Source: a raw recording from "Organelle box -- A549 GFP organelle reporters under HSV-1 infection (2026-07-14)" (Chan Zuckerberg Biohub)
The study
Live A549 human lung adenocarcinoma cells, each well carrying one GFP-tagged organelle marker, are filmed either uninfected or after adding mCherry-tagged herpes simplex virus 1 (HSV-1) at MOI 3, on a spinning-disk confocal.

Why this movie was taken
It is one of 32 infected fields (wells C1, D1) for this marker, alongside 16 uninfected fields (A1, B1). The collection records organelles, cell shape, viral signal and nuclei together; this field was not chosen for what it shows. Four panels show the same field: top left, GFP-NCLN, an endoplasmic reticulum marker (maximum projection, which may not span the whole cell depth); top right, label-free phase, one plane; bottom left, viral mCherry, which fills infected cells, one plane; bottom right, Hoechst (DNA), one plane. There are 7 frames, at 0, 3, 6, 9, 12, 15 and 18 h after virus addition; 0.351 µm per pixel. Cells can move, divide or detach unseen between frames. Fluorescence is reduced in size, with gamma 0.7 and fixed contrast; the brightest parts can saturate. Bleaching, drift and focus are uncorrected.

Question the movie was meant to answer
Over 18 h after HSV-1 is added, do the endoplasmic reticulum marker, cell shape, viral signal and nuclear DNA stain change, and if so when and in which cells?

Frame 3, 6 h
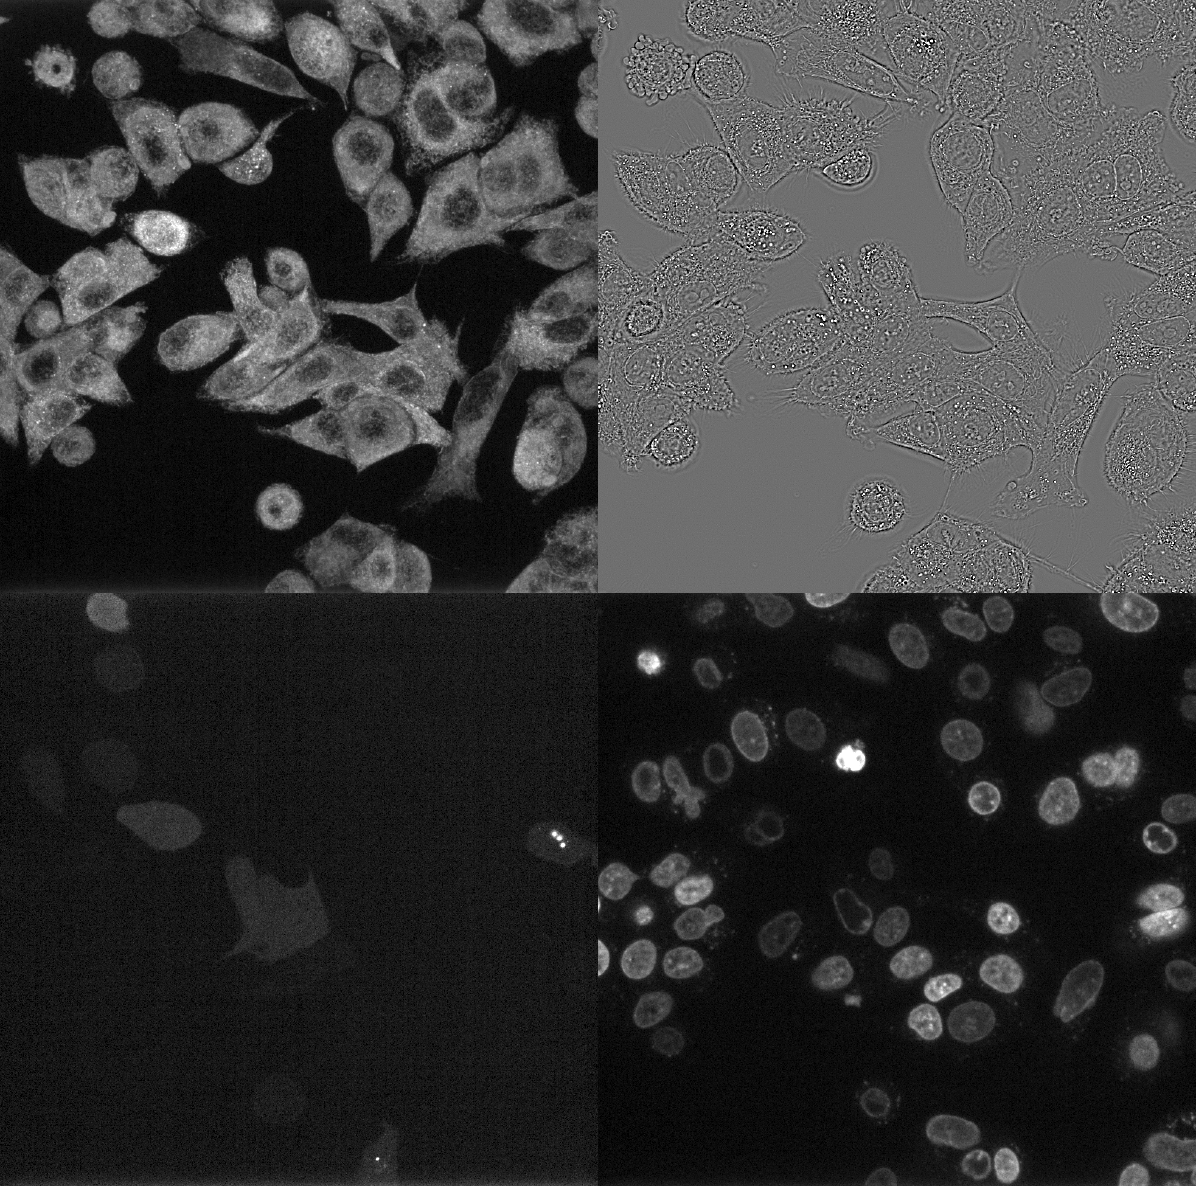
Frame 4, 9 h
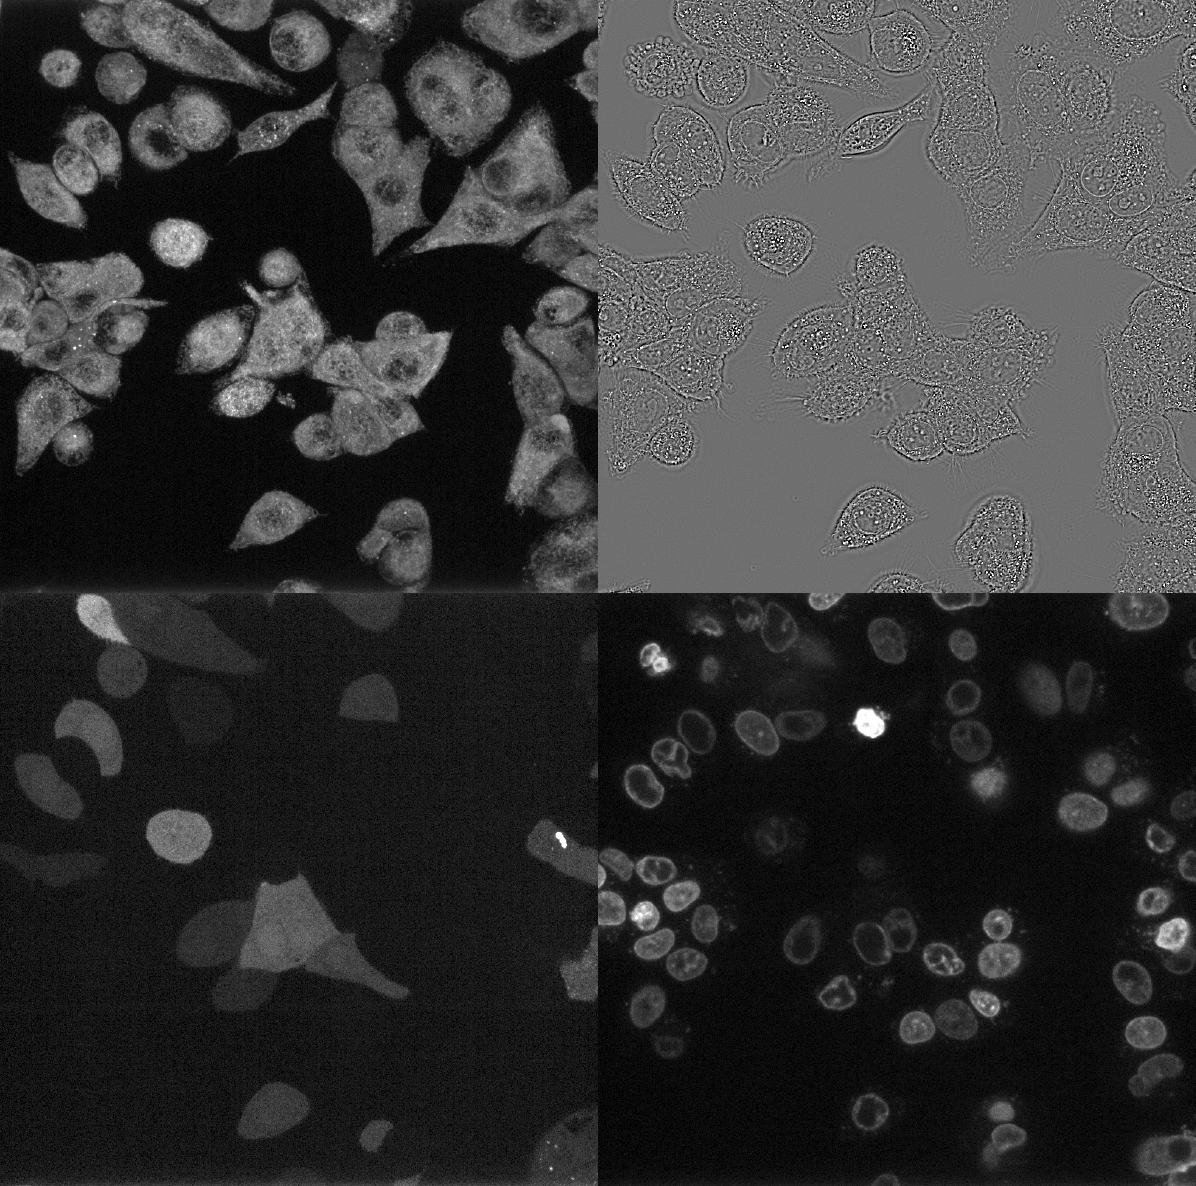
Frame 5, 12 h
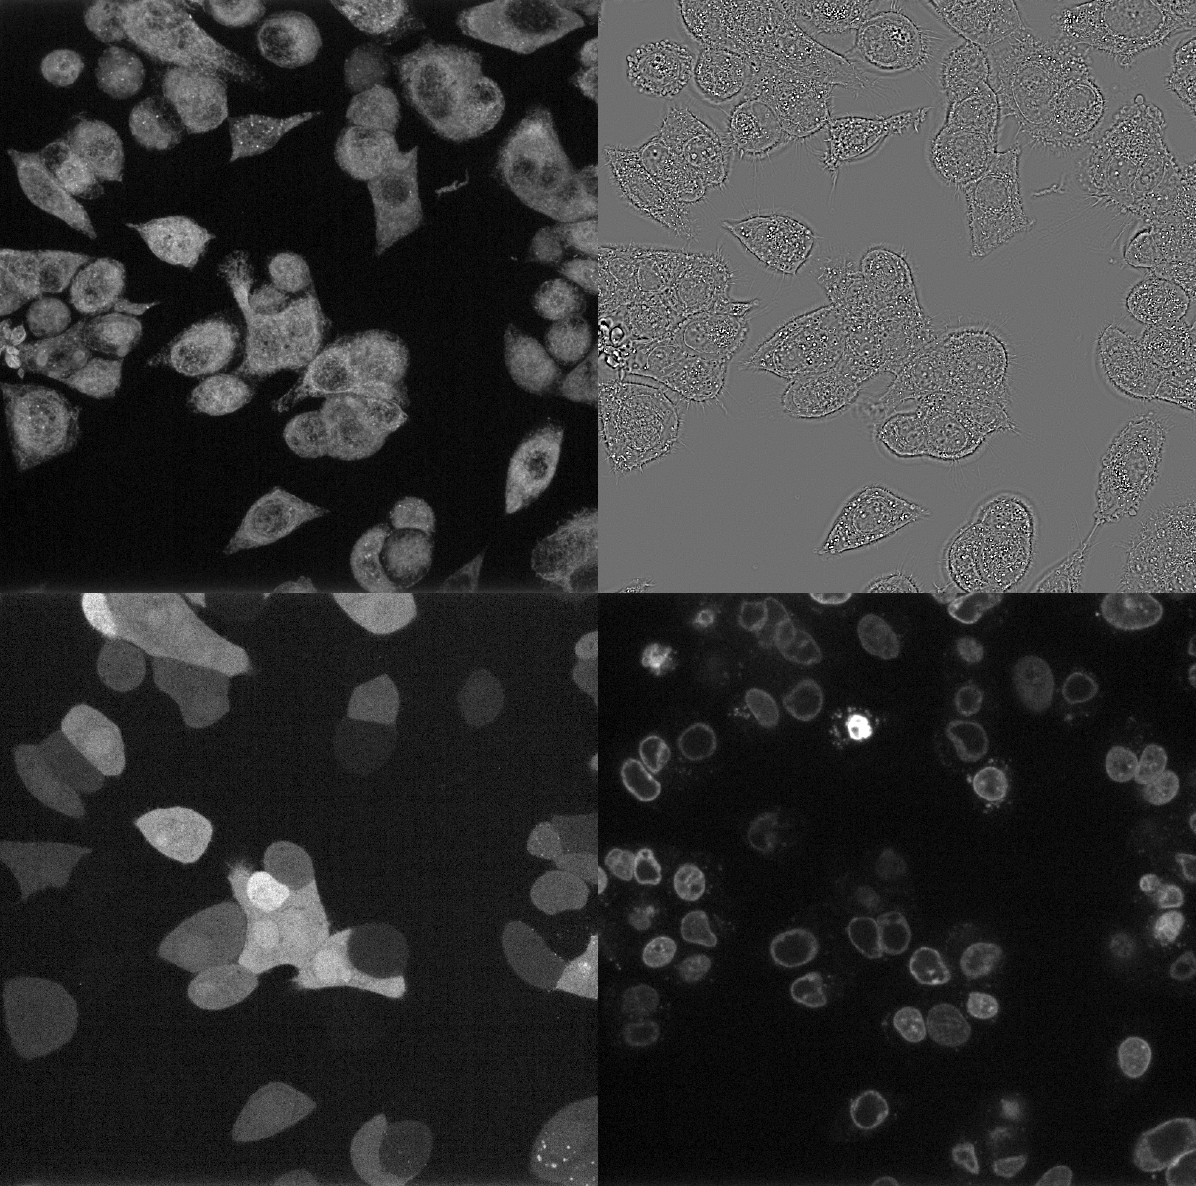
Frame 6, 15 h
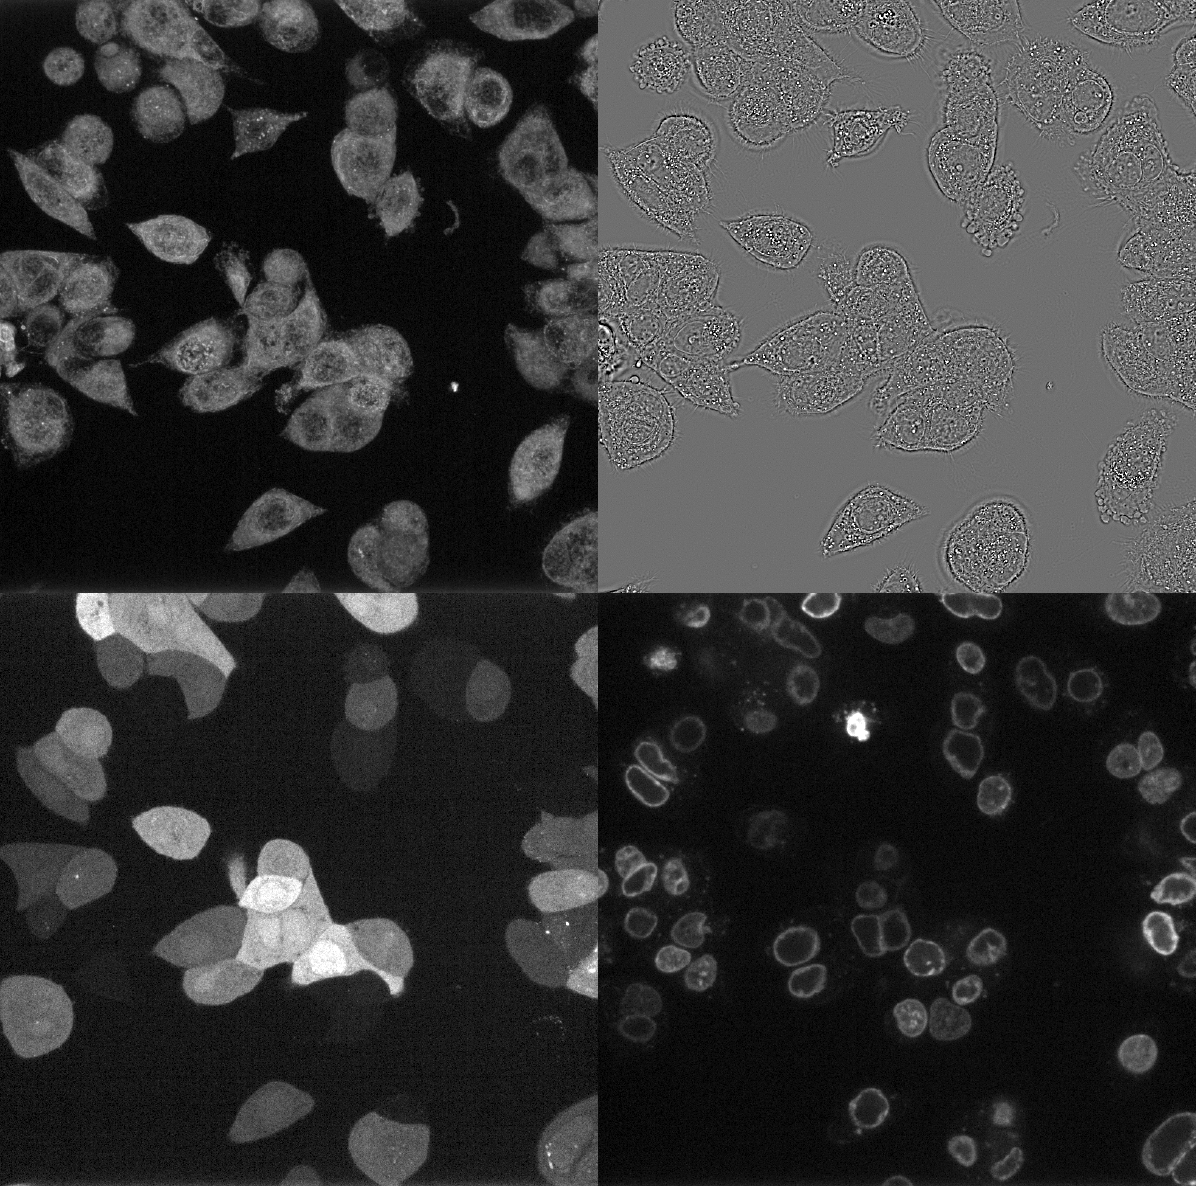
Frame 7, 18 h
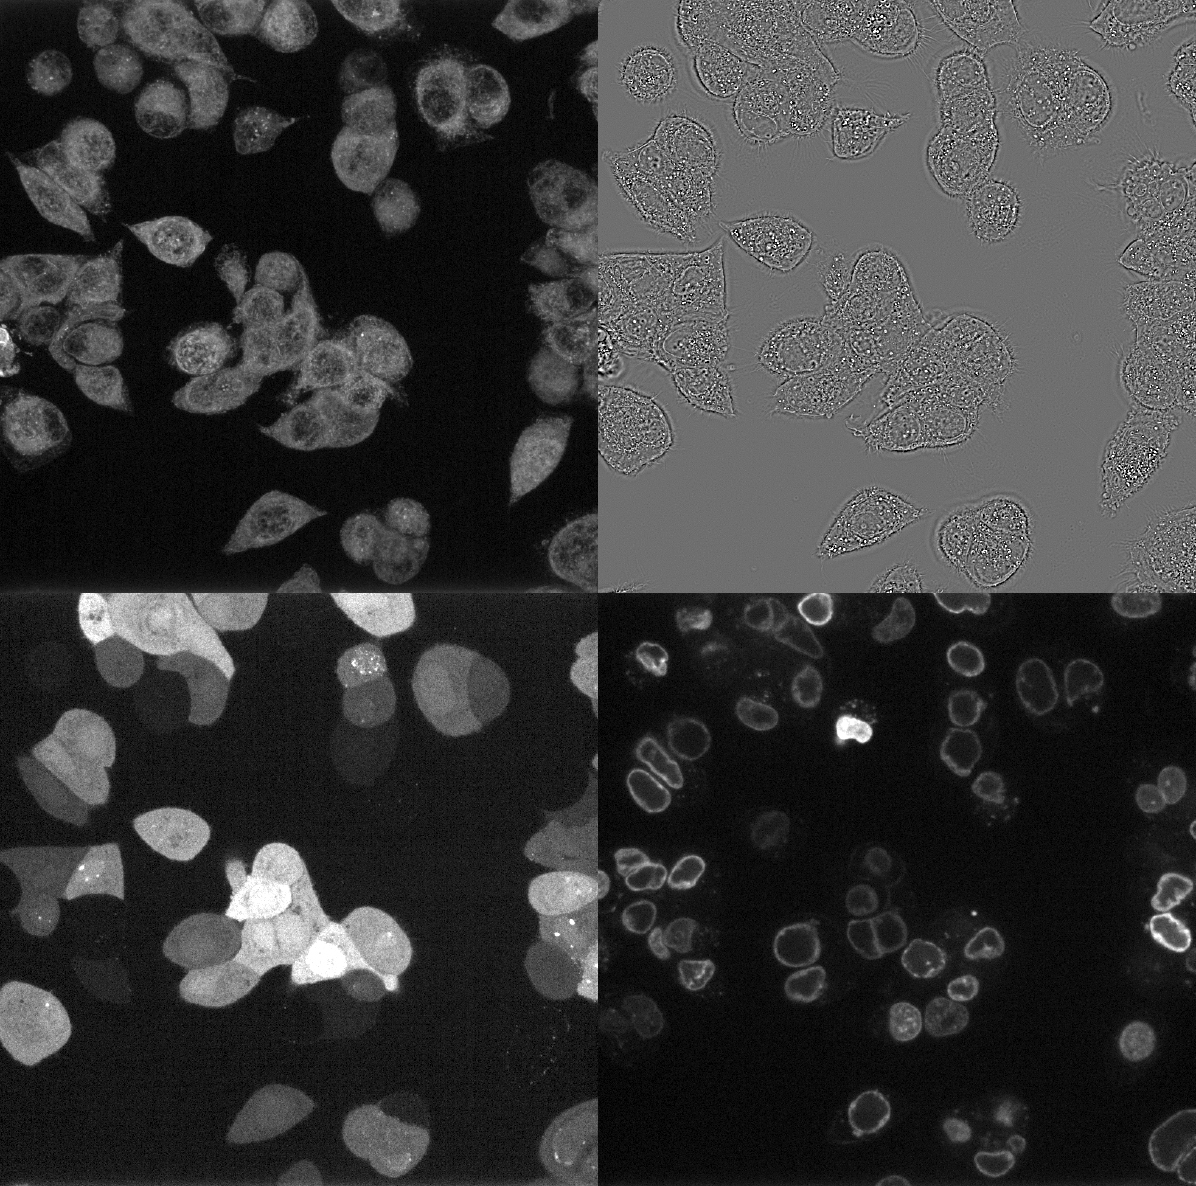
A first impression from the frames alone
MCherry puncta accumulate along the edges of a cell that does not express virus. Seen: an arc of puncta at 15 h extends to both margins by 18 h while the nucleus stays filled and the cytoplasm mCherry-negative. Inference: virions or debris shed by neighbours may be gathering at the cell edge, by surface transport or trapping on retraction fibres. Accumulation without expression would suggest a cell that binds virus but resists or delays infection.

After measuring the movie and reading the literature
Virus-coloured specks on cells not yet making virus
Late in a herpes infection, red specks, probably shed by infected neighbours, appear on cells that are not making the red viral marker, in places as an arc along the cell edge, but having specks did not predict which cells turned red next.

First, what failed. If specks marked cells about to express virus, speck-bearing negative cells should turn positive more often. They did not: 3 of 11 against 18 of 64 without specks. The tracker missed the clearest arc cells in two movies, so the test is weak, but nothing supports prediction. Nor is the edge preference general: it is significant in two movies of well D1 and absent in two of well C1, including this field. Particle identity, surface position, motion and donor cannot be tested.

What stands is the observation in one cell. The spindle cell had no specks at 9 h, one at 12 h, 11 at 15 h and 14-17 at 18 h, while its interior matched the empty dish (0.54 against 0.47 at 18 h; a dim positive cell read 15.6). Its nucleus stayed filled. The 15 h arc was marginal (p = 0.01) and one-sided, 10 of 11 specks at the end nearest a positive group. At 18 h specks lined both margins, but some were well inside and edge hugging was no longer significant (p = 0.13). The cell was not isolated: it touched a positive cell in phase at 18 h.

Specks on negative cells are not camera noise. The same detector found 0 edge specks in 14 frames of two uninfected movies; in all four infected movies they began at 9-12 h and were almost absent from bare dish. Clear arcs recurred in C1_9 and D1_4, not in D1_12. mCherry is one plane, so projection did not create the specks, though the GFP edge they are measured against is projected.

The likeliest explanation is ordinary: infected neighbours release virus or virus-derived material, which ends up on or in cells that missed the first round. Four arc or speck-bordered cells were examined by eye. In C1_9 one rose from 3.1 to 14.8 in 3 h and another began to rise, although the first was already slightly positive. The target and the D1_4 cell stayed negative, over just 3 h after their arcs formed. Neither delay nor resistance is shown. Debris and endosomal uptake remain possible.

No paper accompanies the record. Bergeman et al. 2024 (PMC10883806, opened) already show HSV-1 particles at cell edges and a cluster passed to an uninfected Vero cell that then became infected. New here are only the cell type, the arc of separate specks and its recurrence in a second well.

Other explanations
1) Debris, vesicles or membrane scraps rather than virions: about 40% as to composition; same donor, so it overlaps the best explanation. For: neighbours retract and are filled with mCherry. Not testable here. 2) Taken-up material in endosomes: about 15%, raised because field-wide edge enrichment is absent in 2 of 4 movies and some target specks are deep. 3) The cell's own early product: about 10%; against, no diffuse mCherry and a filled nucleus. 4) Leftover inoculum: about 5%; against, no specks on the target at 0-9 h, though dim or out-of-plane ones could be missed. 5) Noise or autofluorescence: <3%; 0 edge specks in control frames, a few inner peaks (0-2 per frame) in controls and early frames. 6) Cell that resists infection: about 10%. Two arc cells stayed negative, but for only 3 h after the arc formed; the failed prediction test supports neither resistance nor delay. 7) Surface transport or trapping on retraction fibres: untested at 3 h intervals; specks appear over the cell, not on fibres (by eye).

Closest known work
Nearest, opened: PMC10883806, Bergeman 2024. Same: live HSV-1 particles gather at cell edges and contacts; Fig 10B caption describes a cluster passed to an uninfected Vero cell that shows nuclear capsid signal about 4 h later. Differs: Vero cells, capsid tag, 60 s imaging, transfer actually seen. Left as new: only A549 cells, an arc of separate specks, and its recurrence in a second well. Also opened: PMC9412521, added virions bind and diffuse on the surface over minutes; PMC10704452, review of filopodial surfing; PMC6570482, many exposed cells infected abortively, no bound particles in the passages read; PMC8704881, no match to words searched, abstract only used. Abstracts only: PMC5742154, PMC5923088 (light particles, microvesicles).

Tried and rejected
Specks as predictor of expression: no difference. Edge hugging at 18 h: not significant. General edge enrichment in well C1: not significant. Hidden low diffuse mCherry in the target: rejected. Noise, autofluorescence: rejected on two controls. GFP bleed-through: no consistent counterpart. A first field-wide count returned nothing and was replaced. p values treat specks as independent and are optimistic. Imaging: mCherry is a single plane, so the specks are not a projection effect, but specks above or below are missed and focus shifts could change counts; the GFP edge is a maximum projection, so the distance to the edge is approximate. Display clipping at the black point could hide very faint mCherry. Averaging is not involved beyond resizing.

